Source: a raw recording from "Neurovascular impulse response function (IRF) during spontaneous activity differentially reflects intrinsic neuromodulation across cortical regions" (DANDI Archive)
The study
The authors image the dorsal cortex of awake, head-fixed mice by widefield microscopy during spontaneous activity, and ask whether the coupling between neuronal activity and haemodynamics depends on neuromodulation.

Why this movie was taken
It is one of many resting-state recordings, not chosen for what it shows; it may be uneventful. Male Thy1-jRGECO1a mouse Thy1_296, window over one hemisphere, implanted electrode array (edges may show), no stimulus. Left: population neuronal calcium (jRGECO1a). Middle: acetylcholine (GRAB-ACh). Right: total haemoglobin (blood volume, from reflectance). Same field, anterior up, though possibly rotated or mirrored. Brighter is more, relative to each pixel's clip median; grey spans -11.0 to +12.3% dF/F, -16.9 to +26.9% dF/F and -2.1 to +3.2 uM. Clip 0-54 s, 181 frames, 0.3 s apart; middle and right are sampled every 0.6 s with one interpolated frame between. Body movement was highest at about 30-40 s and 46-50 s; pupil was widest at 36-38 s. Single cells are not resolved. Fluorescence was corrected for haemoglobin absorption, but vessel artefacts can remain; motion and bleaching were not corrected for this clip. Smoothed; no spatial scale.

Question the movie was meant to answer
How do calcium, acetylcholine and blood volume vary across the cortex and over time at rest, and how do they relate to each other and to arousal?

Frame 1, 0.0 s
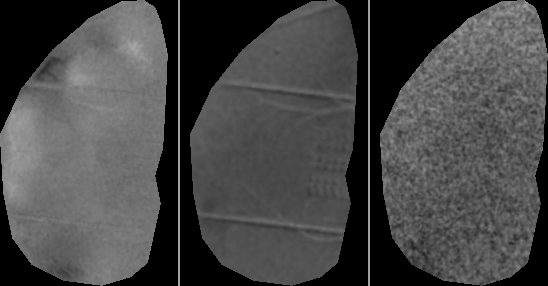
The dorsal cortex of this awake mouse contains three linked systems. Thy1-expressing excitatory neurons carry jRGECO1a, which reports their pooled spiking and dendritic calcium, including signal from processes in the superficial layers. Cholinergic axons, mostly from the basal forebrain, release acetylcholine that GRAB-ACh detects; in other work this release rises with movement and pupil dilation. Arterioles dilate after local activity, usually raising blood volume about a second or more later, and neuromodulators can also act on vessels directly. With no stimulus, the recording probes how spontaneous activity, cholinergic tone and blood volume covary as arousal changes.

At the start, neuronal activity is regionally uneven but modest: calcium is raised in two anterior patches and along the probable lateral margin, and lower in a small anterolateral spot and at the posterior edge, so separate networks are probably at different phases of ongoing activity. Acetylcholine is nearly uniform and slightly below its clip median, consistent with low cholinergic drive, although uncorrected bleaching makes the absolute level uncertain. Haemoglobin lies near its median, with no clear regional pattern above the noise. The paired light-dark lines and dot grid in the acetylcholine map are probably the implant shifted slightly against the cortex, not release.

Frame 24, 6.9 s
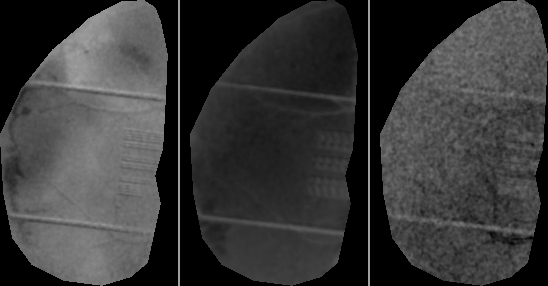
A brief, widespread activation links all three systems near 4 s, after which excitatory activity and cholinergic tone both fall. Calcium surges in medial cortex beside the array at 3.9 s, about 5% above its median, and strengthens posterolaterally by 4.2 s, as GRAB-ACh and blood volume reach a shared peak. Otherwise activity keeps moving between regions: the posterior edge is low at 4.8-5.7 s, and by 6.9 s the lateral margin and anteromedial patch, both raised at the start, are low while the neighbouring anterolateral patch is raised. The lateral loss follows thin dark branches, so it is weak evidence of neuronal quiet.

GRAB-ACh brightens near 1.2 and 4.2 s, dims in between, and sinks to its lowest level so far at 6.9 s, with less loss posteriorly. These reversals rule out bleaching alone, so basal forebrain release is probably fluctuating; body movement and whisking are low at 6-8 s, when it falls. Blood volume dips near 2.4 s, rises widely by 4.2 s, then falls again, most clearly posteromedially. Its rise has begun by 3.6 s, just before the medial burst, so shared vascular drive is likely, but one cycle cannot establish coupling. Tissue shifts sharpen vessel and implant edges, so those local contrasts are unreliable.

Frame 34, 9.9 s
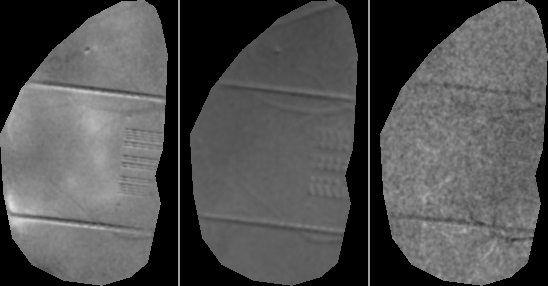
Cholinergic tone deepens into a trough and then recovers across the hemisphere as the animal stirs. GRAB-ACh is lowest at 8.4 s, most strongly anteriorly, then rises steadily; by 9.6 s medial and posterolateral cortex lead and anterior cortex lags by about 4%. The basal forebrain has probably reduced and then resumed release, with less input to anterior cortex or faster clearance there. Body movement and whisking roughly double from 6-8 s to 8-10 s, so the recovery probably belongs to a small arousal rather than to motionless rest.

Excitatory activity shifts from the anterolateral patch, still raised at 9.0 s, to a longitudinal central band and a posterolateral focus by 9.3-9.9 s. The abrupt branching calcium loss at 7.5-7.8 s follows vessels, so it is mostly residual vessel artefact rather than silencing.

Blood volume stays low through 9.0 s, when calcium and acetylcholine are already recovering, then rises broadly by 9.9 s. That order fits delayed arteriolar dilation, but interpolation blurs the lag, and neuronal and cholinergic drive cannot be separated here.

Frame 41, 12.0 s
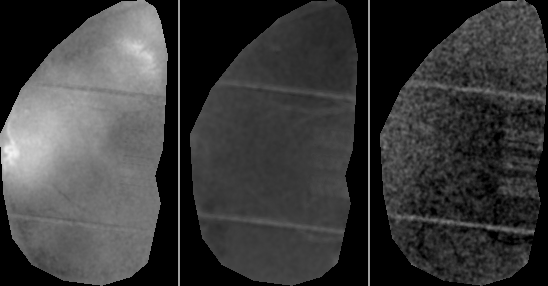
Blood drains from the cortex while excitatory activity keeps switching between regions, so total haemoglobin is not tracking calcium moment by moment. Blood volume peaks at 10.2 s, starts down by 10.8 s and is far lower by 11.4 s, with branching vessels darkening too. The opaque implant strips share only a small part of the change seen in the cortex beside them, which favours a real loss of blood over a lamp change. Arterioles have probably lost dilating drive together, perhaps with a vasomotor component.

Calcium moves from the central patch to the lateral and posterior margins by 10.8 s, ebbs there by 11.4-11.7 s as anterior cortex activates, then surges laterally and anteromedially at 12.0 s. Lateral and far anterior cortex keep the most blood; laterally this is possibly a delayed response to the 10.8 s activity, as the new surge is too recent. The bright branches at 10.8 s are vessel residue.

GRAB-ACh stays high until 10.8 s, then falls by a similar amount everywhere, leaving anterior cortex lowest because it had recovered least. Because blood volume peaks before this decline, falling acetylcholine probably did not start the drainage.

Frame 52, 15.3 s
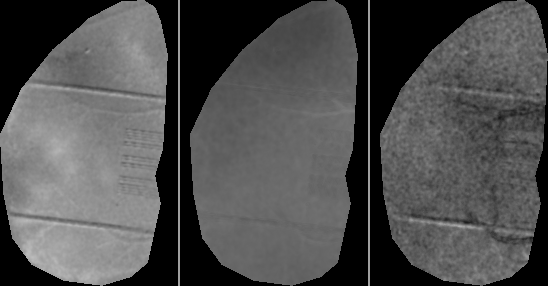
Blood partly refills the cortex while acetylcholine is still falling, so the refill probably was not started by rising cholinergic tone. Haemoglobin is lowest around 12.6 s, begins to recover by 13.2 s and regains more than half of its loss by 13.8-14.7 s, though it stays below its median. GRAB-ACh reaches its trough only at about 13.8 s, again deepest anteriorly, then climbs to just above its median by 15.3 s. At the previous trough acetylcholine recovered first, so the two have no fixed lag here. Movement is minimal at 12-14 s and rises at 14-16 s, so the cholinergic climb coincides with renewed stirring. The calcium surge at 12.0 s precedes the refill by about the usual vascular delay, but the refill is much broader, suggesting shared vascular drive as well.

The lateral excitatory network bursts repeatedly: its calcium collapses by 12.6 s, returns at 13.2 s, then contracts to a more central focus at 13.8 s. Anteromedial and posterior cortex are raised at 14.7 s, and by 15.3 s calcium is rising across most of the cortex. The dark branches at 12.6 and 13.8-14.1 s are vessel residue, though diffuse loss between them at 12.6 s may include real quiet. At 15.3 s blood is still lower medially than laterally.

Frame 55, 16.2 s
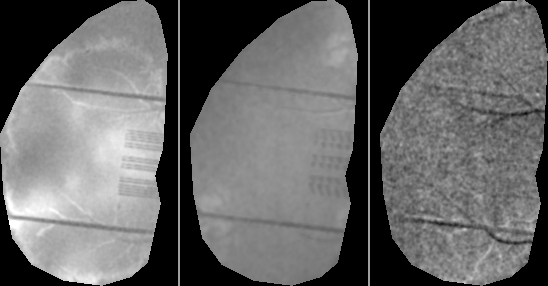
Excitatory activity rises across nearly the whole cortex, most strongly in medial networks, as cholinergic tone climbs with a small movement arousal. Calcium climbs in a longitudinal band beside the array at 15.6 s, peaks across medial cortex at 15.9 s at about 9% above its median and remains high at 16.2 s, while the posterolateral margin is still strengthening. Central-lateral cortex looks dim beside them but stays about 2-3% above its own median, so it is less recruited rather than silenced. The branching lines and jagged anterior arc appear abruptly and look like vessel or window-edge residue, perhaps from a small tissue shift; the smooth medial rise is better evidence of neuronal activity.

GRAB-ACh rises broadly, adding small anteromedial and posterolateral foci by 15.9-16.2 s. The posterolateral one overlaps active cortex but the anteromedial one has no clear calcium match, so stronger local release or a more responsive patch of sensor is possible.

Blood volume stays low medially through 15.6 s, then turns up broadly by 16.2 s, with fine branches beginning to fill while major medial vessels remain dark. The upturn comes about half a second after calcium began its general rise, so early arteriolar dilation is plausible, along with shared drive.

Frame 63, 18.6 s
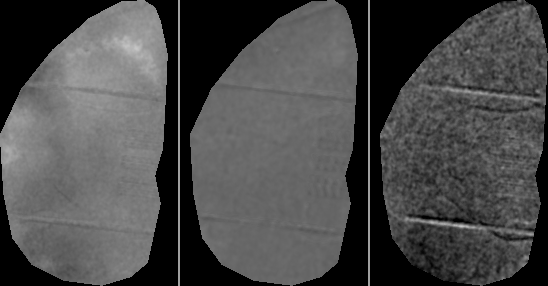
Excitatory activity, cholinergic tone and blood volume rise together across much of the cortex, then subside, probably as a small arousal: body movement and whisking at 16-18 s are the highest so far. Medial and posterolateral calcium stays high through 17.1 s and falls by 17.7 s. A lateral patch then returns at 18.0-18.6 s, again showing partly separate networks; anteromedial brightening at the same time partly follows an arc of vessels, so it is weaker evidence of activation.

GRAB-ACh peaks around 17.1-17.4 s and drops widely by 18.3 s. Its anteromedial and posterolateral foci strengthen and fade with the global signal, which could mean stronger local release or sensor expression rather than independent release events.

Medial and posterior arterial branches gain haemoglobin by 16.5 s and stay full through 17.4 s, while total blood volume peaks at 16.8 s and then drains, with anterior cortex declining first. Filling about 0.6-0.9 s after the medial burst fits arteriolar dilation, but acetylcholine rises too, so their contributions cannot be separated. Residual haemoglobin signal may distort the parallel calcium change, especially along vessels.

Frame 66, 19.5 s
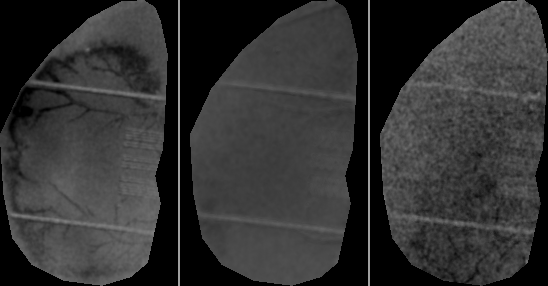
The cortex quiets as the animal becomes still: excitatory activity, cholinergic tone and medial blood volume all ebb together. Body movement and whisking drop to low levels at 18-20 s, and GRAB-ACh dims almost uniformly through 19.5 s, probably because basal forebrain release is waning.

Blood volume stays low overall and is still falling by 19.5 s. Medial cortex loses most, with its branching vessels, while anterior and lateral cortex briefly hold or regain about 0.1-0.3 uM around 19.2 s. That regional difference is small. Delayed dilation after the recent lateral activity could contribute, but so could the earlier drainage of anterior cortex levelling off first.

Excitatory activity probably declines: the lateral calcium patch fades by 19.2 s, and cortex between vessels dims by 19.5 s. The much deeper loss along the lateral margin and anterior arc follows vessels, so it is mostly residual vessel or motion signal, as implant edges sharpen from 18.9 s.

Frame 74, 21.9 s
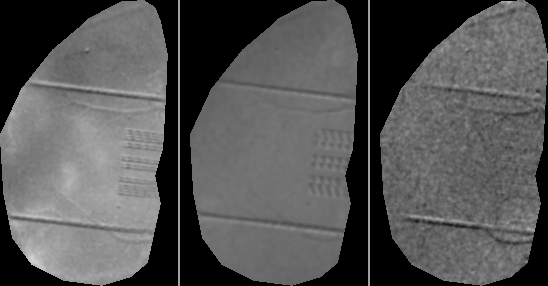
Excitatory activity recovers in separate regional networks as cholinergic tone rises and blood volume returns. Lateral calcium is raised relative to its surroundings at 19.8 s, low at 20.4 s, then strongly raised at 21.6 s with a smaller anterior patch. By 21.9 s both have faded, and activity has moved to a central-medial band, a central focus and the posterolateral margin. This fast switching resembles the earlier alternation between networks. The dark marginal branches disappear by 21.6 s, and one medial vessel turns bright at 21.9 s, so residual vessel signal probably inflates the overall brightening; the smooth patches are better evidence of neuronal activity.

GRAB-ACh reaches its trough near 19.8 s, this time almost equally deep in anterior and medial cortex. Anterior cortex then lags, staying about 3-4% behind medial cortex at 21.0 s, before the signal rises nearly everywhere by 21.9 s, probably as basal forebrain release resumes.

Haemoglobin dips to a low at 19.8 s, recovers slightly by 20.4 s and refills broadly, including medially, by 21.6 s. That refill accompanies the lateral burst too closely to be its delayed response, favouring earlier activity or shared drive.

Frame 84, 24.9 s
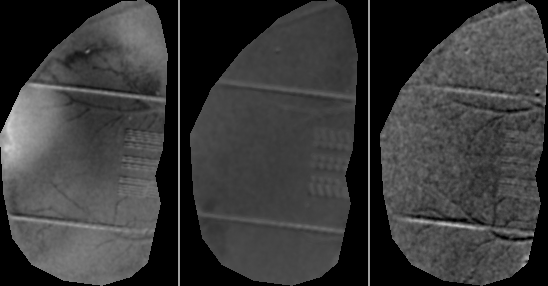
The cortex repeats a slow cycle in which small bouts of movement bring medial excitation and high cholinergic tone, and lateral networks burst as that tone falls. Medial and posterolateral calcium strengthens at 22.5 s as acetylcholine rises, then fades. The lateral network is briefly raised at 23.1-23.7 s, quiet at 24.0-24.3 s, and bursts strongly at 24.9 s with anteromedial cortex, while acetylcholine is low. Earlier medial activation near 3.9, 9.3 and 15.9 s and lateral bursts at 12.0 and 18.0-18.6 s had similar timing, suggesting a cycle of roughly six seconds. Movement and whisking rise at 8-10, 14-18 and 22-24 s and fall between, so the cycle is probably paced by small arousals rather than by motionless rest. The burst is smooth, unlike the dark branching vessel residue around it, so it is probably neuronal; the surrounding calcium loss is less certain.

GRAB-ACh stays high through 23.4 s, then falls widely. Its anteromedial foci return with this peak, favouring a fixed site of stronger release or sensor expression.

Blood volume peaks at 22.8 s, plausibly following the medial activity, drains sharply by 24.0 s, and recovers only a little by 24.9 s, least medially. Because acetylcholine is still falling and the lateral burst has only just appeared, neither readily explains this small recovery.

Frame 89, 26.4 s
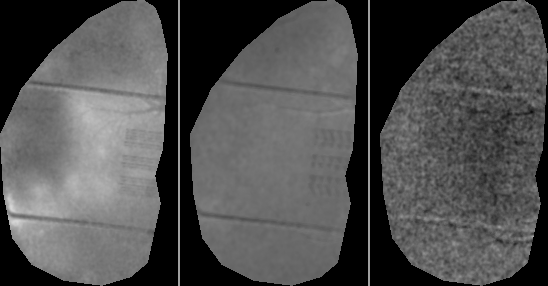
Excitatory activity passes from the lateral network to medial and posterolateral cortex as cholinergic tone recovers, continuing the slow alternation. The lateral burst extends toward the centre by 25.2 s, through either a travelling wave or successive recruitment of neighbouring areas, then collapses by 25.5 s. A small lateral focus returns at 25.8 s. By 26.1-26.4 s the former burst site is quiet, while calcium rises posterolaterally and along the medial band. Dark marginal branches and, later, bright medial vessels are residue that may exaggerate the switch, but the smooth patches are probably neuronal.

GRAB-ACh reaches its trough near 25.2 s, then rises almost uniformly. Troughs near 8.4, 13.8, 19.8 and 25.2 s strengthen the case for a rhythm of about 5.5-6 s, with medial activation accompanying each recovery.

Blood volume stays low medially and does not clearly increase laterally after the burst, so the partial refill stalls. Medial activity at 26.1-26.4 s is too recent for its delayed vascular response.

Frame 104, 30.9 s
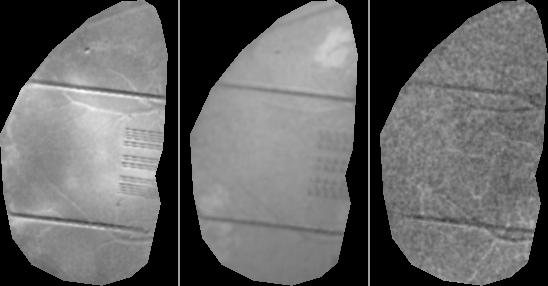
Cholinergic tone completes a faster, shallower cycle, then climbs by 30.9 s to about the level of its 17.4 s peak. GRAB-ACh rises modestly at 27.0 s, sinks only to its median at 28.8-29.4 s, then climbs steeply. This trough comes about 4 s after the last, so the rhythm is less regular than I implied. The strong rise coincides with the start of the high-movement period, so basal forebrain drive is probably increasing with arousal. The anteromedial and posterolateral foci brighten with it, as before.

Excitatory networks still alternate: medial and then posterior cortex activate at 26.7-27.0 s, the posterior edge falls sharply and smoothly at 29.1 s, and medial cortex activates at 29.7 s, posterior and posterolateral cortex at 30.0 s and lateral cortex briefly at 30.3 s. The medial band strengthens by 30.9 s while lateral cortex stays modestly raised.

Blood volume jumps at 27.0 s, drains to a medial low by 29.4 s and refills by 30.9 s. Here calcium and acetylcholine recover first, consistent with delayed dilation. The implant strips scarcely share these swings, so tissue displacement is unlikely to cause them.

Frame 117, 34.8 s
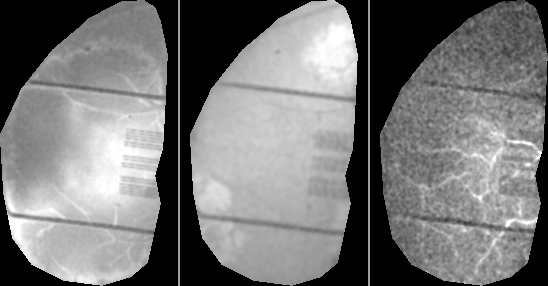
Movement arousal replaces the alternating rhythm with a sustained state: medial excitatory networks erupt and stay active, acetylcholine keeps climbing and blood fills the medial arterial tree. Medial calcium fades at 31.5-32.1 s, then surges at 32.4 s and recruits central, posterolateral and posterior cortex at 32.7 s, the largest activation so far. It weakens but remains well above its median through 34.8 s, joined by posterolateral and posterior cortex, while lateral cortex stays close to its median. Bright posterior branches are probably vessel residue.

GRAB-ACh pauses near 32.4 s and then rises widely without its expected trough, so the rhythm depends on state. The same two foci grow most, consistent with stronger release or sensor expression there.

Haemoglobin falls everywhere between 31.8 and 33.0 s, by about 1.2 uM, and rebounds by 33.6 s. The fall starts before the calcium surge. The implant strips change little and their edges barely shift at 33.0 s, so displacement does not explain it. In other mice, locomotion onset briefly empties draining and meningeal veins (PMC11931294), and such a venous effect may contribute. From 33.6 s medial arterial branches persistently gain blood, about a second after the surge, likely through arteriolar dilation, while anterior cortex loses blood by 34.8 s. Because the anterior acetylcholine focus is strongest there, acetylcholine alone does not set blood volume; local neuronal activity matches its pattern better.

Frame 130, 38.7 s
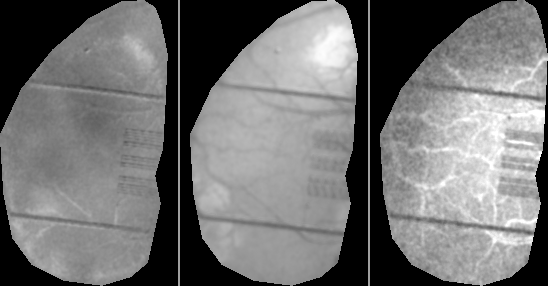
Acetylcholine reaches the height of arousal, medial blood volume keeps growing, and then the sustained excitatory state ends abruptly. GRAB-ACh peaks near 36.6 s, within the period of widest pupil, falls by about a quarter to 37.8 s and then holds until 38.4 s, consistent with strong basal forebrain release. Its darkening vessel branches coincide with blood filling, so they are probably residual absorption, which may also exaggerate the early decline.

Medial calcium stays high while lateral cortex stays near its median, and central foci appear at 36.6-37.5 s, strongest at 36.9 s. Calcium weakens by 38.1 s and collapses medially by 38.4 s, as lateral cortex partly recovers by 38.7 s. Acetylcholine is still high, so cholinergic tone alone does not maintain the medial activity, although it starts to fall again within half a second. A new anteromedial calcium patch overlaps the long-standing acetylcholine focus, which had no such calcium match as it grew.

Haemoglobin dips widely at 36.6-37.2 s, but the arterial branches stay filled and the implant strips do not share the dip, so it is neither arterial constriction nor simple displacement. Blood volume then jumps to its highest so far at 37.8 s, most medially, and is only slightly lower at 38.7 s. This persistence just after calcium falls fits delayed dilation following sustained activity, although acetylcholine may contribute.

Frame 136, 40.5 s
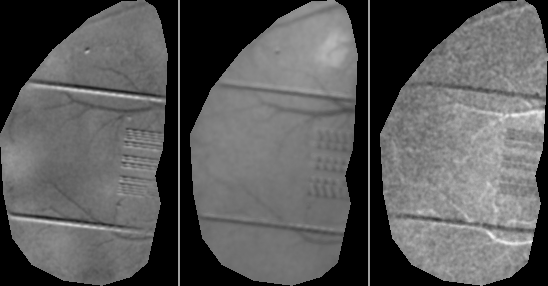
Arousal winds down: cholinergic tone falls, the medial arterial tree drains, and brief regional bursts replace sustained excitation. GRAB-ACh dims steadily across the cortex; its posterolateral focus has nearly gone by 39.9 s and the anteromedial one shrinks but persists, probably because basal forebrain release falls below clearance as movement ebbs.

Fine medial arterial branches and surrounding cortex lose haemoglobin from 39.0 s, and the branches have lost most of their extra filling by 39.6 s, about a second after calcium collapsed, consistent with arterioles constricting once neuronal drive ends. Falling acetylcholine overlaps this loss, so it may contribute. Blood volume reaches a brief low at 39.6 s and partly returns by 40.2 s, most in anterior cortex, which levels the regional contrast. Two large medial vessels stay filled after the fine branches have emptied, as veins carrying the outflow would, although tissue shift also sharpens their edges.

Calcium rises at the lateral margin at 39.3 s, posteriorly at 39.9-40.2 s, then laterally again by 40.5 s, so network alternation is probably resuming. The anteromedial calcium patch vanished by 39.0 s while its acetylcholine focus persisted, weakening the link I suggested; dark branches are vessel residue.

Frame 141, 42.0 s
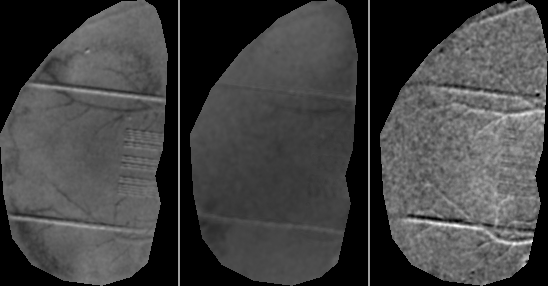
Cholinergic tone keeps falling as movement arousal ends, and the lateral excitatory network bursts again. GRAB-ACh drops at a steady 4-5% per second, much as it has since about 38.4 s, crossing its median near 41.4 s; the anteromedial focus is gone by 41.7 s, and by 42.0 s the cortex is about 5% below its median. This is too fast for bleaching, so basal forebrain release has probably dropped with movement, leaving clearance to dominate. Medial, central and posterolateral cortex are now lowest and anterior cortex least reduced, unlike the deepest earlier troughs.

Lateral calcium, raised since 40.5 s, extends toward the centre by 41.4 s, shifts posterolaterally by 41.7 s and vanishes by 42.0 s, as if the burst travels or recruits neighbouring areas in turn. Lateral activation during falling acetylcholine matches the earlier alternation. The dark anterior arc and branches at 42.0 s are mainly vessel residue.

Medial cortex keeps draining, evening out the haemoglobin map, consistent with withdrawal of both neuronal and cholinergic drive. Lateral cortex shows no clear blood gain yet. The two large vessels stay filled, as draining veins might, but they sharpen at 42.0 s with the implant edges, so this is not good evidence of refilling.

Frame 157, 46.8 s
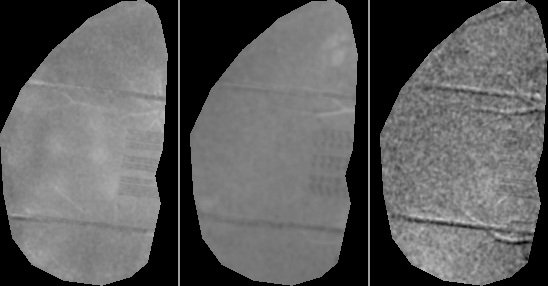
Cholinergic tone sinks to its quiet level after the movement bout, then rebounds as the next one begins. GRAB-ACh bottoms at 43.8 s, about 12% below its median, while the animal is still; this is no deeper than the 8.4 s trough, so release has probably returned to its low resting level rather than undershot it. Medial and posterolateral cortex are lowest and far anterior cortex least reduced. The signal then climbs steadily, passes its median by 46.2 s and reaches about 4% above it by 46.8 s, when the anteromedial foci and a faint posterolateral one return. Movement and whisking are already rising at 44-46 s, which fits renewed basal forebrain drive.

Lateral calcium is low through 43.2 s, though dark vessel residue exaggerates this, then a broad lateral band activates briefly at 43.8 s at the bottom of the trough. Short regional events follow: medial cortex at 44.7 s, an anterolateral patch at 45.3 s and the lateral margin at 45.9 s. By 46.8 s calcium is raised widely, with central foci like those of the previous arousal.

Blood volume stays slightly above its median through the acetylcholine trough, so low cholinergic tone alone does not drain the cortex. It rises a little at 45.6 s, most posteromedially, and is nearly unchanged at 46.8 s, while the other two signals climb.

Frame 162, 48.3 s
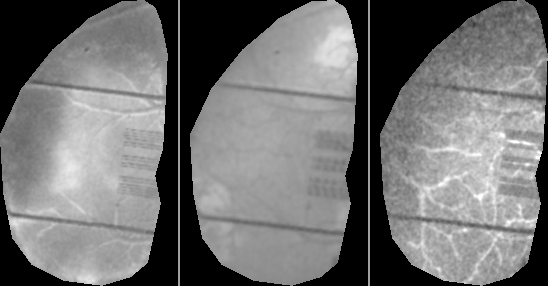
A second bout of movement arousal takes hold, and the cortex repeats the earlier sustained pattern. Excitatory activity surges at 47.1 s across medial and central cortex; the tissue shifts in that frame and sharpens vessels and edges, but medial calcium stays almost as high through 48.3 s, so the surge is mainly neuronal. By 47.4 s lateral cortex lies near its median beside a strong central band, a contrast that lasts through 48.3 s, probably because movement-related networks are engaged while lateral ones are not.

GRAB-ACh rises widely and grows most at the same anteromedial and posterolateral foci, consistent with renewed basal forebrain release.

Haemoglobin dips to a brief low at 47.4 s. The implant strips do not share it, so it is a change in the tissue, like the dip at the start of the first bout. Central, medial and posterior arterial branches then fill from about 47.7-48.0 s, roughly a second after the calcium surge, with surrounding cortex following, as expected if arterioles dilate first. Implant structures stay dark, supporting real filling. Anterior cortex remains low despite its strong acetylcholine focus, so blood again matches neuronal activity better.

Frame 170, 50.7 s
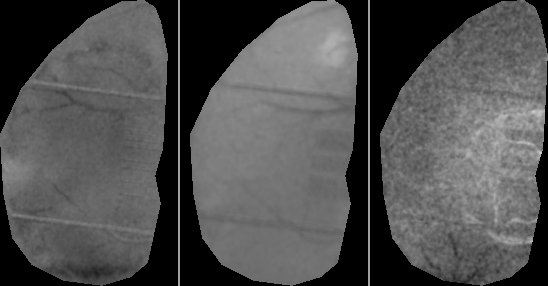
The second arousal state ends in the same order as the first: sustained excitation collapses while cholinergic tone is still high, then acetylcholine falls. Central calcium weakens after 48.6 s, medial calcium lingers beside the array through 49.2 s, and both have largely gone by 49.5-49.8 s. Posterior cortex then drops sharply at 50.1 s and remains low through 50.7 s. That drop includes a smooth area, so it may contain a brief neuronal silence, but its darkest rim branches along posterior vessels, which also lose blood. A lateral focus appears at 50.7 s, as it did after the previous bout, suggesting that network alternation is resuming.

GRAB-ACh and its two foci hold through 49.8 s, then dim, the posterolateral one nearly vanishing, probably as basal forebrain release wanes.

Blood volume peaks around 48.6-49.2 s, then drops by about two thirds by 49.8 s across all regions while acetylcholine remains high, so declining cholinergic tone probably did not start the loss. Medial cortex and its arterial branches keep the most blood, plausibly a delayed trace of their longer activity.

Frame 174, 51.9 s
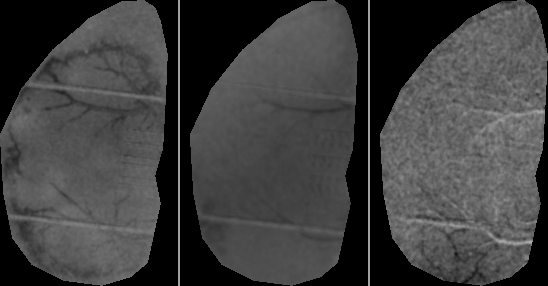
Cholinergic tone collapses and the lateral excitatory network bursts, closely repeating the end of the first movement bout. GRAB-ACh falls at about 7% per second around 51 s, faster than after the first bout, and its anteromedial focus is gone by about 51.6 s. Movement has dropped to its lowest level, so basal forebrain release has probably dropped sharply too, leaving clearance to dominate. Medial and posterolateral cortex are again lowest, so faster clearance or earlier loss of input there is possible.

The lateral calcium focus spreads toward the centre by 51.0 s, weakens by 51.3 s and has largely faded by 51.9 s. The posterior loss moves to the posterolateral edge at 51.0 s, then lifts by 51.6 s. Its changing position could reflect a brief travelling neuronal silence, but it hugs the window margin and follows vessels in part; the dark margin and branches at 51.9 s are mostly vessel residue.

Medial cortex loses its remaining blood excess, and its fine arterial branches are empty of extra blood by 51.0 s, flattening regional contrast within about two seconds of its calcium fall, consistent with delayed arteriolar constriction. Falling acetylcholine may add to it. Large vessels stay filled after the fine branches have emptied, possibly as draining veins, although displacement sharpens their edges.

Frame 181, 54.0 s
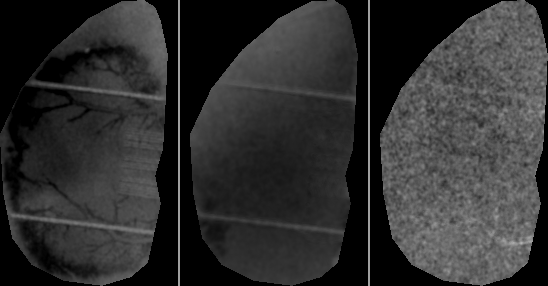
Cholinergic tone keeps sinking after the second movement bout, while excitatory activity breaks into brief regional bursts. Apart from a brief halt near 52.8 s, GRAB-ACh falls to the end, reaching about 9% below its median at 54.0 s, lowest centrally and least reduced anteriorly. It approaches but does not reach the earlier troughs. Each of these lows comes when the animal is still, so basal forebrain release is probably returning to its quiet level. The early troughs were deeper, so bleaching need not be invoked.

Calcium is raised relative to its surroundings in a small lateral-central focus at 52.2 s, posterolaterally at 52.5 s and posteriorly at 53.4-53.7 s, then dims centrally by 54.0 s. This order could be a travelling wave or successive recruitment. The black anterior arc and lateral branches flicker along vessels, so they are mainly residue. Total haemoglobin is near its median there, so this residue probably does not come from blood volume; oxygenation or imperfect correction are possible. The smoother medial loss at 52.2 s may include real neuronal quiet.

Blood volume stays near its median with little regional pattern until anterior and central cortex lose a little by 54.0 s. As after the first bout, collapsing acetylcholine is not matched by a comparable drainage, so cholinergic tone alone does not set blood volume. The large vessels keep some extra filling until about 52.8 s, which fits venous outflow, but their changing edge contrast makes this uncertain.

